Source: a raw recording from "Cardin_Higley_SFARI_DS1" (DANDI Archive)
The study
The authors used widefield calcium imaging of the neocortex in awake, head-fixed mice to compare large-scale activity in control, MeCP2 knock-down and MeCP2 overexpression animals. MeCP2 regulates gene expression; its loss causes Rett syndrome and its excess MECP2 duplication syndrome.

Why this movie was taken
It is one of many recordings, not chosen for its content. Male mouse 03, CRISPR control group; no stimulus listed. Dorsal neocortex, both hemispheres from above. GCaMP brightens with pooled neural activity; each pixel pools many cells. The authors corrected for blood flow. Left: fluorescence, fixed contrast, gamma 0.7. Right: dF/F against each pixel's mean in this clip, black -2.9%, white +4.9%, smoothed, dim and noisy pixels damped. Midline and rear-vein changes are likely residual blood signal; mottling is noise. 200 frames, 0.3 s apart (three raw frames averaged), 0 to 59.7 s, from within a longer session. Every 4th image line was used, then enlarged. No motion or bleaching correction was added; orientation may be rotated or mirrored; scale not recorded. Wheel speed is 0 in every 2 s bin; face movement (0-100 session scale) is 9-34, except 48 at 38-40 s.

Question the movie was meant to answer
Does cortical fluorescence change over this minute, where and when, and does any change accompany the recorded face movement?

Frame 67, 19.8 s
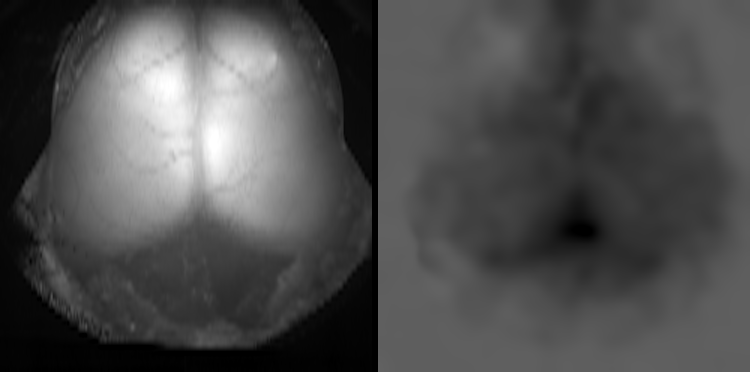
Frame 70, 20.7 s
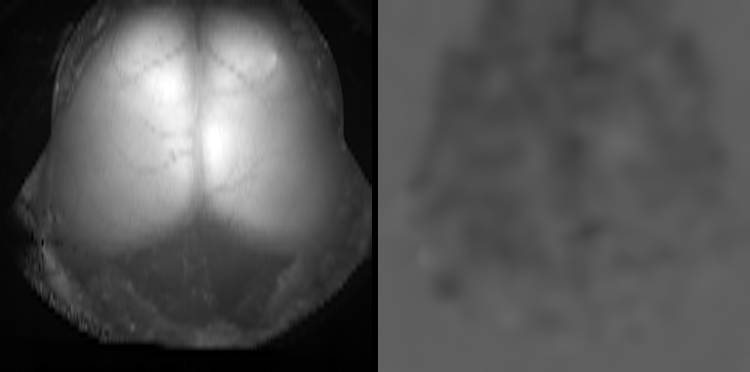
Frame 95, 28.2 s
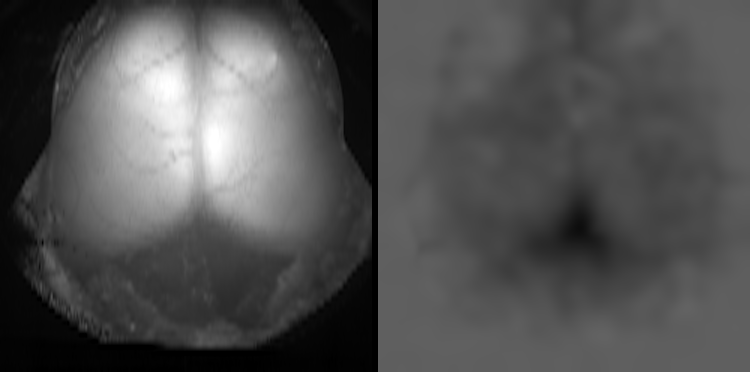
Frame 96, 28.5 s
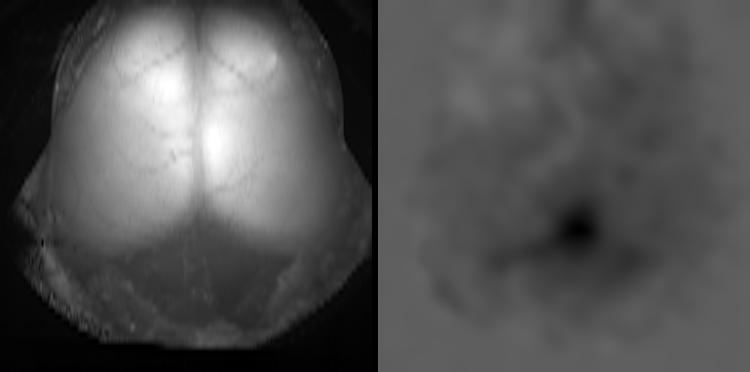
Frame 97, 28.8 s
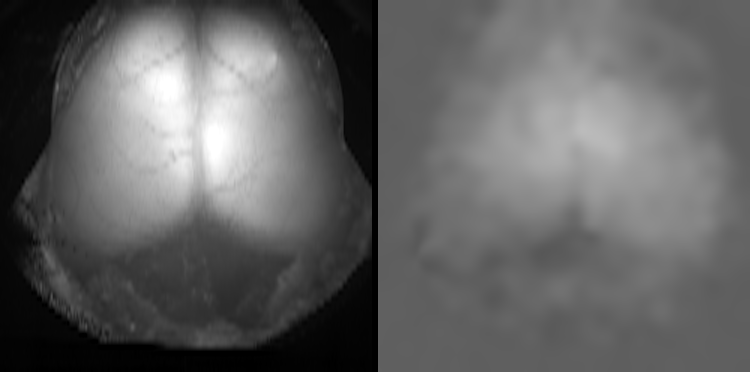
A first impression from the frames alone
Two separable bilateral cortical patterns with different relations to face movement. Seen: matched anterolateral frontal bands appear without medial foci at 17.1, 26.4, 57.3 and 58.8 s. The large medial bursts leave these bands among the least gaining areas. Six of the seven large medial bursts fall in 2 s bins with a face score of 29 or more, whereas isolated frontal bands come at about 9-16. Established: orofacial and anterolateral motor areas lie in this part of frontal cortex and can be active during planning or mouth movement. Inference: one network follows the recorded face measure or arousal. The other follows something it misses, such as licking, jaw or tongue movement, preparation or a quiet-state rhythm. The exceptions at 37.5 and 54.0 s (scores 30 and 34) come just before medial bursts.

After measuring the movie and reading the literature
Frontal cortex flashes separately from central bursts
In a resting mouse, matching strips at the front and sides of both cortical hemispheres brighten briefly on their own, separately from larger central bursts that go with face movement, but neither this clip nor a second session of the same mouse shows that the strips prefer moments when the face is still.

What speaks against the finding comes first. The proposed split by face movement does not hold. By a fixed rule the main clip has five isolated frontal events, with face scores 9, 17, 10, 30 and 11 (circular-shift p 0.10). The same mouse's second session has seven, with mean score 39.9 (clip mean 37.7, p 0.73). The reader's four hand-picked times do score low (p about 0.02), but only two of them pass the rule, and choosing moments away from medial bursts already removes most high-face bins.

What is seen is a spatial separation. Matching bands at the front and sides of both hemispheres rise while medial and posterior cortex stays flat: 5 times here and 7 times in the second session. The rule gives 0 events for each of five other paired regions here, and 0-1 there. Across all movies this is 2 of 5 mice, with one event in the second mouse and by-eye ROIs, so the claim is limited essentially to one mouse. In seven medial bursts, 12 of 14 frontal readings are among the least gaining tenth of cortex, though they still gain 0.5-1.5%. Medial cortex follows face movement: 6 of 7 bursts score at least 29, and the relation persists outside bursts (rho 0.65).

Separate does not mean independent. Frontal and medial traces correlate at 0.88, the common component holds 85% of variance, and in the second session isolated falls (8) match rises (7).

Could processing create it? Display and smoothing are unlikely: the raw panel gives the same traces, and the rule uses short differences, so the clip-mean baseline cancels. Smoothing and pooling broaden the bands and could merge neighbouring areas. Averaging three raw frames hides timing below 0.3 s, and two-second face bins cannot order 0.3-1 s events. The minute is an excerpt, so event rates and face coupling may differ over the session. Motion is excluded. Blood signal is unlikely in the main clip (vein change at most 0.85% in size) but not excluded without the calcium-independent channel.

The likeliest cause, untested, is ordinary spontaneous activity of anterolateral/orofacial motor cortex; licking, jaw movement or preparation remain possible. A lead before bursts is clear in 3 of 7 (p 0.10).

No source paper was available. The nearest paper opened, PMC8285666, already separates focal frontal activity from widespread movement activity in a licking task. Only a resting example, essentially from one mouse, is added.

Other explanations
1. Unscored mouth, tongue or jaw acts drive the frontal events (about 35%; a version of the best explanation). For: location and ALM literature. Against: nothing measured; the face score may already include the mouth.
2. Frontal events prepare medial bursts (about 15%). For: frontal rises at 19.8, 36.9-37.8 and 54.0 s come 0.3-0.9 s before bursts. Against: clear in 3 of 7 bursts, absent at 5.4, 46.8 and 49.2 s; event-triggered p = 0.10.
3. Selection explains the low face scores (about 70%, for the claimed dissociation only). 'Isolated' excludes most high-face bins. For the reader's four hand-picked bins the mean is 11.75 against a non-burst median of 17 (p about 0.02, a check, counter-evidence to this rival); with rule-based events p is 0.10-0.13.
4. Gain difference within one common signal (about 15%). For: PC1 85%, r 0.88. Against: frontal rises with flat or falling signal elsewhere (frames 58, 125, 181).
5. Residual blood signal (about 10%). For: no independent channel, and vein signal varies. Against: rear-vein change is only -0.85 to +0.39% at the 5 main-clip events; rises are fast and focal.
6. Brain motion (under 3%): excluded by a check. An intensity-based estimate did correlate at 0.78 with the frontal signal, as expected if frontal brightening mimics a shift.

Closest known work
Nearest: PMC8285666 (opened; passages only). Widefield imaging and electrophysiology in delayed licking. Same: once movement is accounted for, a focal frontal (ALM) activity remains beside widespread movement-related activity. Differs: trained task. Left as new: only an untrained, resting example with paired frontal events, in one mouse over two sessions plus one event in another mouse.
PMC7332290 (opened): widefield ALM activity covaries with tongue, hindlimb cortex with hindlimb. Differs: cued task.
PMC10255067 (opened): ALM neurons modulated around spontaneous licking. Differs: single neurons.
PMC12871110 (opened): resting cortex-wide motifs, some before movement. Differs: Shank3 study; associative/motor motifs.
PMC9671502 (opened): cortex-wide activity predicts spontaneous movement. Differs: no isolated frontal pattern in the passages read.
PMC13345138 (opened): behaviour alters resting network states. Differs: voltage imaging.
PMC12779545 (opened): video predicts ALM firing. Differs: task electrophysiology.
PMC11136495 (opened): neuron groups related to walk or whisk. Differs: two-photon.
PMC7179949 (LocaNMF): search result only, not opened. Earlier work on resting widefield modules was seen only in reference lists, not read.

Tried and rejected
Motion (a check apparent, a check rejected). Frontal lead before bursts: p 0.10. Frontal-minus-posterior against face: whole clip rho -0.46 to -0.49 (mean), but -0.13 (p 0.55, mean) and -0.32 (p 0.13, maximum) in non-burst bins; excluding also the bin with the strongest frontal event, -0.29 (p 0.19) and -0.51 (p 0.015). The last favours the first reader, but it drops a counterexample after the fact. Other clips, mean/maximum: -0.53/-0.43 (rec_16170813), -0.48/-0.45 (rec_16170889), 0.06/-0.18 (rec_16170826), -0.13/0.00 (rec_16170885), 0.23/-0.11 (rec_16170811); the first two lean towards a negative relation, as expected when frontal cortex gains least in movement bursts. Medial-minus-posterior against face is positive in the main clip (0.70/0.67) and inconsistent in rec_16170811 (0.22/-0.11). The 30-bin circular test cannot go below p 0.033; nothing was corrected for multiple tests.

